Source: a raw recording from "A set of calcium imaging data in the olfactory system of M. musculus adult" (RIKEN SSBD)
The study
The collection holds in vivo two-photon calcium recordings from sensory neurons, their axon terminals in olfactory bulb glomeruli, and mitral/tufted cells of adult mice. It compares activity during nasal airflow and during odors at several dilutions.

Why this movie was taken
It is one trial of a concentration series, which also has blank and 'Hex' trials; it was not chosen for what it shows. The mouse is alive and tracheotomized, with artificial sniffing, one cycle per 0.6 s (inferred). GCaMP3 (brighter when calcium rises) is thought to label mitral/tufted cell dendrites in glomeruli (inferred). Odor: butyric acid 1:100 (from the file label). Stimulus times are not recorded; onset near 55 s is inferred from other sampled trials of the series, and the end is unknown. Both panels show the same 509 x 24 µm strip, 0.66 µm per pixel, enlarged 3x. Top: fluorescence, lightly smoothed. Bottom: dF/F against the mean of 48-53 s, 4 µm blur: black no change, red +30%, yellow +80%, white +150% or more, blue -25%, cyan -50%. The 207 frames, each the mean of 3 scans, are 0.106 s apart, covering 48.0-69.8 s of a 73 s recording. Motion and bleaching are uncorrected, so drift or focus change can mimic signal; detector offset is not subtracted.

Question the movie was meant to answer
Does fluorescence in this strip change during the trial, and if so where, when, and in what relation to the sniff cycle?

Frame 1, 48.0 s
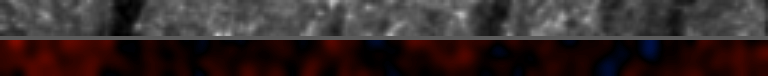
The strip probably crosses several glomeruli of the olfactory bulb, where mitral and tufted cells spread their apical dendrites as the mottled, GCaMP3-bright neuropil seen here. The dark gaps that cut across it are probably unlabelled space between glomeruli or blood vessels; a single plane cannot tell which. From other work, each glomerulus collects axons from sensory neurons that express one odorant receptor. Their glutamate depolarizes the mitral/tufted tufts and calcium enters, while periglomerular and other interneurons limit how strong and how long the response is. Airflow alone can drive this pathway, since many sensory neurons also respond to mechanical force, so each artificial sniff may bring a calcium pulse even without odor. Butyric acid, expected near 55 s, tests which glomeruli its receptors feed and whether the odor adds to, reshapes or suppresses that rhythm.

For now the dendrites are at pre-odor rest. Most of the neuropil lies within about 4% of its own 48-53 s mean; the tufts at both ends sit slightly higher, averaging 5-7% with a few stronger patches, and a few small spots in dimmer tissue fall below. That mild elevation could be one phase of a sniff-driven cycle, but a single frame cannot separate it from noise, bleaching or brain movement.

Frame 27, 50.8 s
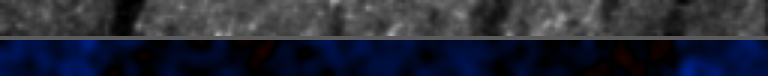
Before any odor is expected, the mitral/tufted tufts are probably already being driven by airflow, with calcium rising and falling by roughly 6% around its mean at the two ends and 3-4% elsewhere. Much of the neuropil is slightly high at 48.0 s, low at 48.4 and 49.0 s, mixed at 49.4 s, high again at 49.8 s and low now. The highs return every 0.6 s through the whole interval, which confirms the earlier idea that the elevation was one phase of a sniff rhythm.

The glomeruli at the two ends swing most. The brightest one, between two dark gaps, was partly raised at 48.4 s while its neighbours were low, and it peaks about 0.1 s before the ends in nearly every cycle, so it follows a different phase. Rhythmic brain movement is an unlikely cause, because the tissue shifts sideways by no more than about 0.1 µm with the rhythm and all parts of a tuft brighten together. GCaMP3 decays slowly enough to blunt such a fast cycle, so true calcium swings may be larger. No sustained response has started.

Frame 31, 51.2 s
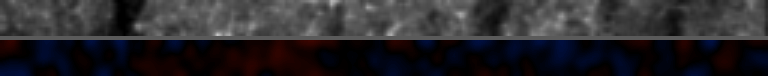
The mitral/tufted tufts appear to pass through one airflow-driven cycle, and not all glomeruli peak together. From the shared trough at 50.8 s, the brightest glomerulus and the dimmer neuropil beside it rise first, at 50.9 s. By 51.0 s most of the strip, including both ends, is modestly raised. The broad neuropil beside the widest dark gap peaks around 51.1 s and stays slightly high now, while the brightest glomerulus has already slipped to or below its mean.

The widespread high at 51.0 s and the mixed state now fall at the phases expected from the 0.6 s rhythm, and the early rise strengthens the idea that the brightest glomerulus leads. Such offsets could reflect receptor-specific sensitivity to airflow or differing local inhibition. One end falls from about 4% above to 6% below its mean in 0.2 s, a small change that GCaMP3 can follow, since its signal decays in about 0.2 s in heart cells (PMC4630588).

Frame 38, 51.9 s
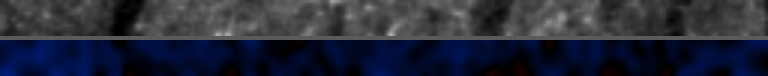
The mitral/tufted tufts probably go through another airflow-driven calcium pulse, and the glomeruli again do not all move together. Most of the neuropil is low at 51.3-51.4 s, rises at 51.6 s, partly holds at 51.7 s and is low again by 51.8-51.9 s. That puts successive highs and troughs roughly 0.6 s apart, as the sniff predicts.

The brightest glomerulus and the dim neuropil beside it rise first again, at 51.4 s, while both ends are still low. The broad neuropil beside the widest gap stays raised late, at 51.7 s. Repeated cycles with this order make a real offset more likely, perhaps from receptor-specific airflow sensitivity or local inhibition.

Nearly all the neuropil drops within about 0.1 s after 51.7 s, but only by 2-6%, which GCaMP3 can report if airflow drive ends abruptly. Every part of a tuft dims together and its texture does not shift, so shared brain movement explains little of this. No response outlasts a cycle.

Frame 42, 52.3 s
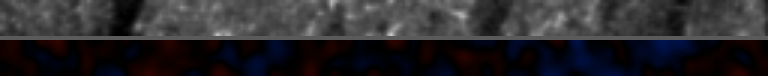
The mitral/tufted tufts probably go through another airflow-driven calcium pulse, and the same glomerulus leads. From the shared trough at 51.9 s, the brightest glomerulus and the dim neuropil beside it rise first, at 52.0 s, while both ends remain low. By 52.1 s one end and the central neuropil have joined, and the broad neuropil beside the widest gap and the far end follow by 52.2 s. Now the leaders are already below their mean, while the later tissue is near it or slightly raised.

Early rise followed by early fall in the same place, over successive cycles about 0.6 s apart, supports a real phase offset of roughly 0.1 s. It also makes one uniform brightness change across the strip unlikely. Receptor-specific airflow sensitivity or local inhibition could produce the offset. Rhythmic tilting of the brain through focus is less likely, because dendrites and background within a glomerulus brighten and dim together and the timing changes at glomerular borders. No pulse outlasts its cycle.

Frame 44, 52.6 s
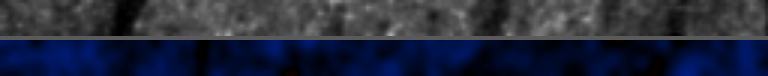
The mitral/tufted tufts reach the trough between two probable airflow-driven pulses. The neuropil that was near its mean or slightly raised at 52.3 s is mostly below it by 52.4 s, and nearly the whole strip is low now, by roughly 4-8%, with both ends among the lowest. This trough comes about 0.6 s after the one at 51.9 s, so the rhythm continues to match the sniff. Calcium is probably being pumped out or buffered between bursts of sensory input.

The brightest glomerulus, which fell first and was low at 52.3-52.4 s, has stopped falling while the ends have sunk further. That fits its earlier lead, though the difference is small and a rise has yet to be confirmed. A dip of this kind, recurring every cycle, need not mean inhibition below rest.

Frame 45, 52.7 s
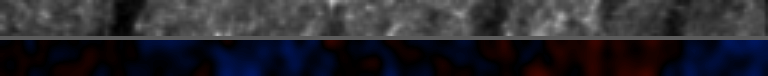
The mitral/tufted tufts probably begin the next airflow-driven calcium pulse, and the same tissue leads. The brightest glomerulus and the dim neuropil beside it go from 2-4% below their mean to 2-3% above it. This is the rise that was still to be confirmed at 52.6 s. The neighbouring far end is still low, as is much of the broad neuropil beside the widest gap, while the centre is mixed. The opposite end has already climbed from its trough to about its mean, so it again runs ahead of the far end.

The leaders' rises at 50.9, 51.4, 52.0 and 52.7 s average 0.6 s apart, as the sniff predicts. Receptor-specific airflow sensitivity would explain a fixed order, with glutamate release reaching threshold sooner in some glomeruli. A brain that tilts with each cycle could also repeat its order, but it should shift texture or brighten some structures while dimming others, and neither is evident, so a neural origin is favoured.

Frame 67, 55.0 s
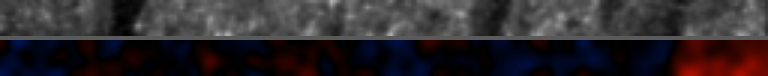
The mitral/tufted tufts in the far-end glomerulus are probably starting to respond to butyric acid. Their GCaMP3 signal is up by about 11% on average, and by about twice that in patches, having been near its mean at 54.6 s and about 6% below it 0.1 s ago. The rise stops at the dark gap bordering that glomerulus, while the other tufts average within about 2% of their mean. Such confinement fits input from one receptor type, whose sensory axons release glutamate into a single glomerulus, and is hard to explain by shared brain movement.

Timing supports this too: it comes near the inferred odor onset and close to the expected trough of the airflow rhythm, when this end is usually low. A single frame cannot yet show that it lasts.

Until then, the rhythm continued, with lows at 53.1 and 54.2-54.3 s and partial highs at 53.4 and 54.6 s. The central neuropil briefly rose to about 8-10% at 53.4 s, with one small spot near 20%, but was back near or below its mean by 53.6 s.

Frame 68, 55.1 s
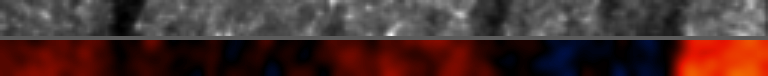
The far-end glomerulus is climbing steeply, so its mitral/tufted tufts are very probably receiving strong butyric acid input. Their GCaMP3 signal goes from about 11% to 37% above the mean in 0.1 s, across the whole visible tuft and still bounded by the dark gap. The fluorescence itself brightens while the texture stays in place, which argues against movement. Glutamate from sensory axons is probably depolarizing many dendrites together, so calcium enters faster than it is cleared.

The opposite end and the central neuropil rise to about 11%, close to when the next airflow pulse is due but already about twice the usual pulse, so odor input may be arriving there too. The usual leaders, the brightest glomerulus and the dim neuropil beside it, stay 1-2% below their mean although their own rise is due now. Interneurons driven by the active neighbour might be suppressing them, but a missing pulse in one cycle could equally be timing drift or noise.

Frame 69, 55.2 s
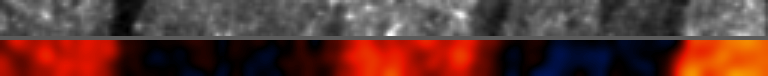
Butyric acid is now probably recruiting two more glomerular regions, with mitral/tufted tufts at the opposite end and in the centre more than doubling their GCaMP3 rise, from about 11% to 24-31%, in 0.1 s. That far exceeds their usual airflow pulse. The far-end tufts still lead, at about 47%, having begun about 0.1 s earlier. Receptors more sensitive to butyric acid would bring their sensory neurons to threshold sooner within the same sniff, but faster odor access to those neurons could do the same.

The central response stops sharply against the broad neuropil, which stays near its mean although no wide dark gap separates them. This probably marks two abutting glomeruli with different receptor input. Such patchiness argues against shared movement, though persistence must still be shown.

The usual leaders remain slightly below their mean past their expected rise, and the broad neuropil's pulse is weak as well. This is compatible with suppression by interneurons, but timing drift remains possible.

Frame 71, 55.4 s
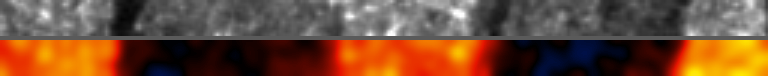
Butyric acid input is probably still building in all three responding regions, with calcium entering mitral/tufted tufts faster than it is cleared. GCaMP3 in the opposite end and the centre climbs from about 24-31% to 45-51% in 0.2 s, while the far-end tufts rise more slowly, from 47% to about 64%. The far end still leads, but the gap is narrowing, either because its input is levelling off within this sniff or because the later regions are on their steepest phase.

The ends keep rising close to when their airflow pulse would usually be falling, and the centre already far exceeds its brief rise at 53.4 s. Both points strengthen the odor reading, though a full cycle has yet to pass.

The broad neuropil stays within about 10% of its mean. The usual leaders remain flat or slightly low and have skipped the pulse due near 55.1 s, compatible with weak lateral inhibition but not proof of it; the activated centre now outshines them.

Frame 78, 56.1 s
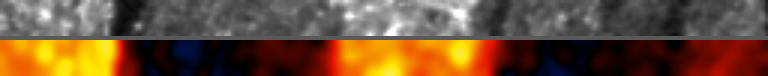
Butyric acid now produces two kinds of response, brief in the far-end glomerulus and sustained in the opposite end and the centre. The far-end mitral/tufted tufts hold near 61-65% until 55.6 s, then fall to about 32% by 55.8 s and 15% now. The opposite end reaches about 63% by 55.5 s and then stays near 58-68%, while the centre levels near 50-65%. Both have outlasted a full sniff, answering the doubt left by the centre's rise at 53.4 s.

The far end's plateau confirms that its drive was levelling off, and its fall as the others hold argues against shared bleaching or global movement. It halves in about 0.2 s, close to the decay of GCaMP3 itself (about 0.2 s in heart cells, PMC4630588), so calcium entry has probably stopped almost outright. Its sensory axons may have adapted or fallen silent, or interneurons may have cut transmitter release or inhibited the dendrites.

The remaining neuropil stays near its mean, with a gradient of roughly 10% beside the centre that may be its out-of-focus light. The leaders' airflow pulses are much smaller than before odor, but they show no clear, growing suppression.

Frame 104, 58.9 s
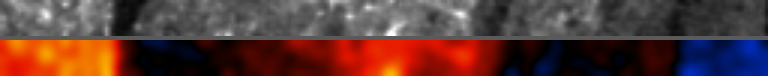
The far-end mitral/tufted tufts have swung from brief excitation to sustained suppression, while the two other responding regions decline. Far-end GCaMP3 returns to its mean near 56.5 s, is 9% below it by 57.1 s and settles at 11-12% below. Its airflow pulse, about 4% either way before odor, has also vanished.

The whole tuft dims by a similar fraction with its texture in place, which argues against focus change, and in a no-odor trial it neither falls nor loses its pulse. In other mice, suppressed mitral/tufted calcium nearly always comes with less glutamate release onto the tufts (PMC8059884). Sensory axons that adapted or were silenced by strong odor therefore probably explain both losses best, though local inhibition remains possible.

The opposite end holds near 63-71% until about 57.7 s, then eases to 48%. The centre's core falls sniff by sniff, its peaks going from about 74% at 56.4 s to 47% at 58.7 s, with troughs between. In other odor trials responses last to about 61.5 s, so these declines probably reflect adaptation or inhibition rather than odor removal. The remaining neuropil resumes small pulses, but now out of step with the core and roughly 0.25 s off its own pre-odor timing, so the airflow rhythm has been rearranged.

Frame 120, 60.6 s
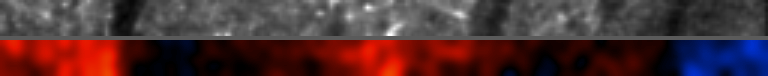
The two excited glomerular regions keep losing calcium while the far-end mitral/tufted tufts stay suppressed, so the odor response is winding down without a shared return to rest. GCaMP3 at the opposite end eases from about 48% to 24%, and the centre wavers down to roughly 15-25%. Because odor in other trials of this series lasts to about 61.5 s, adaptation or growing inhibition is more likely than odor removal.

The remaining neuropil still pulses, with modest highs at 59.2, 59.7 and 60.3 s and lows between, so the sniff rhythm continues. The usual leaders also drift upward, from about their mean to 5% above it averaged over a sniff, perhaps as weak excitation or released inhibition. The far end sits about 12% low through all phases, now for over 3 s, and shows no detectable pulse. That fits lost sensory drive or sustained inhibition and makes a simple after-hyperpolarization less likely.

The centre's core instead dips when its neighbours rise, at 59.7 and 60.3 s. It keeps its pre-odor sniff phase, and its dendrites and background brighten and dim together without shifting, so this is probably odor-driven calcium locked to another phase of the sniff. It is the neighbours that changed their timing.

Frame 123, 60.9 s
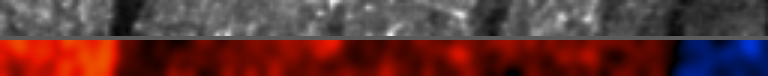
Airflow probably drives another calcium pulse through most mitral/tufted tufts, about 0.6 s after the high at 60.3 s, while the far-end glomerulus again stays out of it. The broad neuropil and the tissue up to the far end's dark gap rise from 1-8% to roughly 10-16% above their mean, but beyond the gap GCaMP3 stays about 11% low. This strengthens the idea that sensory drive there is lost or inhibited.

The opposite end climbs from about 24% to 33%, starting by 60.7 s, so sniff input still adds to its declining odor response. The usual leaders are near their mean until 60.7 s and then rise to about 10-13% together with their neighbours. Their pre-odor lead is absent in this and the preceding cycles, perhaps through altered inhibition or odor-changed sensory drive.

The centre's core falls from about 25% to 11%, again opposite to its neighbours. The fall runs through the whole core while its texture stays in place, so it is more likely the trough of the core's own sniff-locked calcium cycle than movement or focus change.

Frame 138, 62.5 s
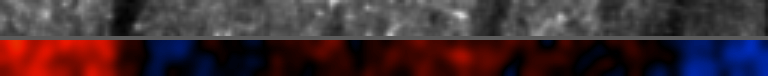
The odor response is now close to confined to the opposite-end glomerulus, where mitral/tufted GCaMP3 eases from about 33% to 23%. Persistent sensory input, long-lasting dendritic depolarization or slow calcium clearance could each leave this tail.

The centre's core peaks once more at about 21% at 61.1 s, then stays at 2-10% from 61.4 s with a small remaining sniff ripple. Its margin toward the far end holds at 8-16%. Sustained excitation in the core has probably nearly ended.

The broad neuropil and the usual leaders crest near 9-15% at 61.4-61.6 s and fall back to within 3% of their mean by 62.5 s, which outlasts a single sniff trough. Odor responses in other trials collapse at this same time, so odor delivery probably ends near 61.5 s and these tufts lose a weak late excitation or are re-inhibited.

The far-end tufts stay about 12% low without a pulse, extending suppression beyond 5 s and past the probable end of odor. Lost sensory drive or lasting inhibition still fits. Bleaching is less likely, since the neighbouring neuropil has not sunk below its mean.

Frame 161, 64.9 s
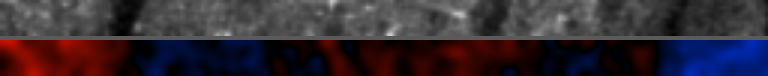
Calcium in the opposite-end mitral/tufted tufts is still draining toward baseline, more clearly by the end of this interval. GCaMP3 there holds near 23-28% until about 63.3 s, eases to roughly 18-19% by 64.5 s and is about 13% now. The values at 62.5, 63.7 and 64.9 s, each two sniff cycles apart, also fall, so the sniff phase cannot explain the decline. With odor probably gone, fading sensory drive from retained odorant or slow calcium clearance remain possible.

The broad neuropil is low at those same three moments and near its mean or slightly raised at 63.3 and 64.5 s, so sniff input continues. The centre's core keeps a small ripple of its own, still out of step with these neighbours.

The far-end tufts stay 12-14% low at every phase and without a pulse, nearly 8 s after suppression began, with no sign of recovery while the excited glomerulus winds down. Lost airflow drive or persistent inhibition fits best. Bleaching and drift are less likely, since the neighbouring neuropil stays near its mean and the tuft keeps its texture.

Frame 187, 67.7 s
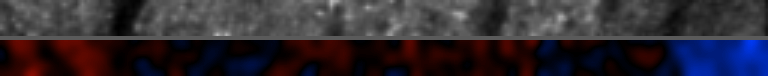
The odor response is nearly over in the opposite-end mitral/tufted tufts, and what remains looks increasingly like their airflow rhythm. At matched trough phases their GCaMP3 falls from about 13% at 64.9 s to 7% at 66.7 s and 4% at 67.3 s. It briefly returns to 13% at 66.3 s, when a sniff high is due, and is about 7% now. Calcium is probably being cleared as residual drive fades, while each sniff still adds a small pulse.

The 66.3 s pulse also lifts the usual leaders and the tissue up to the far end's dark gap, whereas the broad neuropil only returns to just above its mean. Beyond that gap the far-end tufts remain about 14% low, over 10 s after suppression began. Their missing pulse still fits lost sensory drive or local inhibition. Slow drift may add a little, since the deficit has deepened by about 2% since 60 s. It does not easily explain a low that appeared within a second of excitation and abolished the pulse.

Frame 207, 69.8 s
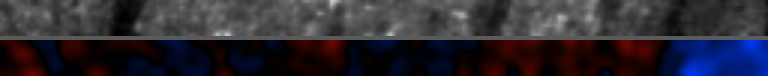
The opposite-end mitral/tufted tufts have nearly finished returning to baseline, and what calcium signal remains probably follows airflow. Averaged over a sniff their GCaMP3 is only about 5% above the mean, and it is 3-4% at matched phases, both at 68.0 s and now. In between it reaches about 7% at 68.7 s, when a sniff high is due.

That same high lifts the usual leaders and the tissue up to the far end's dark gap. The leaders rise slightly before the opposite end again, by about 0.06 s averaged over the last several seconds, so part of their pre-odor lead has returned. The timing of the rhythm against the centre's core remains altered.

The far-end tufts stay about 14% low at every phase and without a pulse, over 12 s after suppression began. Lost sensory drive or lasting inhibition is the likelier reading, with a small contribution from drift possible, and the recording ends without a recovery to decide. Overall, butyric acid probably excited three glomerular regions for different lengths of time and silenced one of them afterwards, while shifting the sniff rhythm of their neighbours.

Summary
Each glomerulus gathers sensory axons expressing one odorant receptor, which excite mitral/tufted tufts while interneurons limit the response (known from other work). Before odor, the tufts' GCaMP3 signal rose and fell by about 3-6% every 0.6 s. Airflow probably drove this rhythm: the tissue hardly moved with it, and each glomerulus brightened as a whole at its own phase.

At 55.0 s, near the inferred butyric acid onset, calcium began rising in the far-end glomerulus; the opposite end and the centre followed about 0.1 s later. The far end reached about 65%, fell from 55.6 s and passed below its mean by 56.6 s. It then stayed 11-15% low, without an airflow pulse, to the end.

The opposite end peaked near 70% and declined over more than 10 s, to about 3% by 69.8 s. The centre reached 55-75%, fell sniff by sniff, and its core was mostly within 10% of its mean from 61.4 s. The tissue between kept pulsing around its mean, with shifted timing. The declines began while odor was probably still present, so adaptation or inhibition is likelier than odor removal.

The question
The movie answers most of this. Fluorescence changes in three regions, with borders that global movement cannot explain. At 55.2 s all three are raised while their neighbours stay near their mean; at 60.9 s the opposite end is still raised and the far end low; at 69.8 s only the far end's deficit remains clear. A no-odor trial of the same strip shows none of these responses: its far end stays within about 2% and keeps its pulse. In 'Hex' trials the responses collapse near 61.5-62 s, which probably marks the end of odor.

The relation to sniffing is clear in period, since the 0.6 s rhythm appears in every region before odor and in all five trials. Odor changed it in three ways. The far end lost its pulse, the centre's core kept its phase, and the other neuropil shifted by roughly 0.15-0.3 s, so it pulsed out of step with the core. No such shift occurs in the blank. Sniff times are unrecorded, so phases are relative, and this is one butyric acid trial.

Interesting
1. The far-end glomerulus responds first, for about 1 s, then goes low and silent. The low begins within a second of the response, spares its texture and is absent in the blank, so I am fairly sure it is real; slow drift may add a little. In other mice suppressed mitral/tufted calcium nearly always comes with reduced glutamate input (PMC8059884), so adapted or silenced sensory axons are my first guess. Image the axon terminals, lower the dose, and block GABA receptors locally.

2. The opposite end outlasts the centre by several seconds, although both start together. Receptor affinity, adaptation or local inhibition could set response duration. I am fairly sure of the difference, but not of its cause. Compare dilutions with recorded odor offset, imaging terminals and tufts.

3. The tissue beside the far end's dark gap led the pre-odor pulses by about 0.1 s, and leads in the blank and 'Hex' trials too, so its lead is reproducible. In this trial the lead vanished during odor, when the pulses of the tissue around the core shifted by up to half a cycle. Odor-evoked inhibition paced by the active glomeruli could do this, but my confidence in that cause is low. Record the sniffs, repeat the trial, and image sensory terminals.

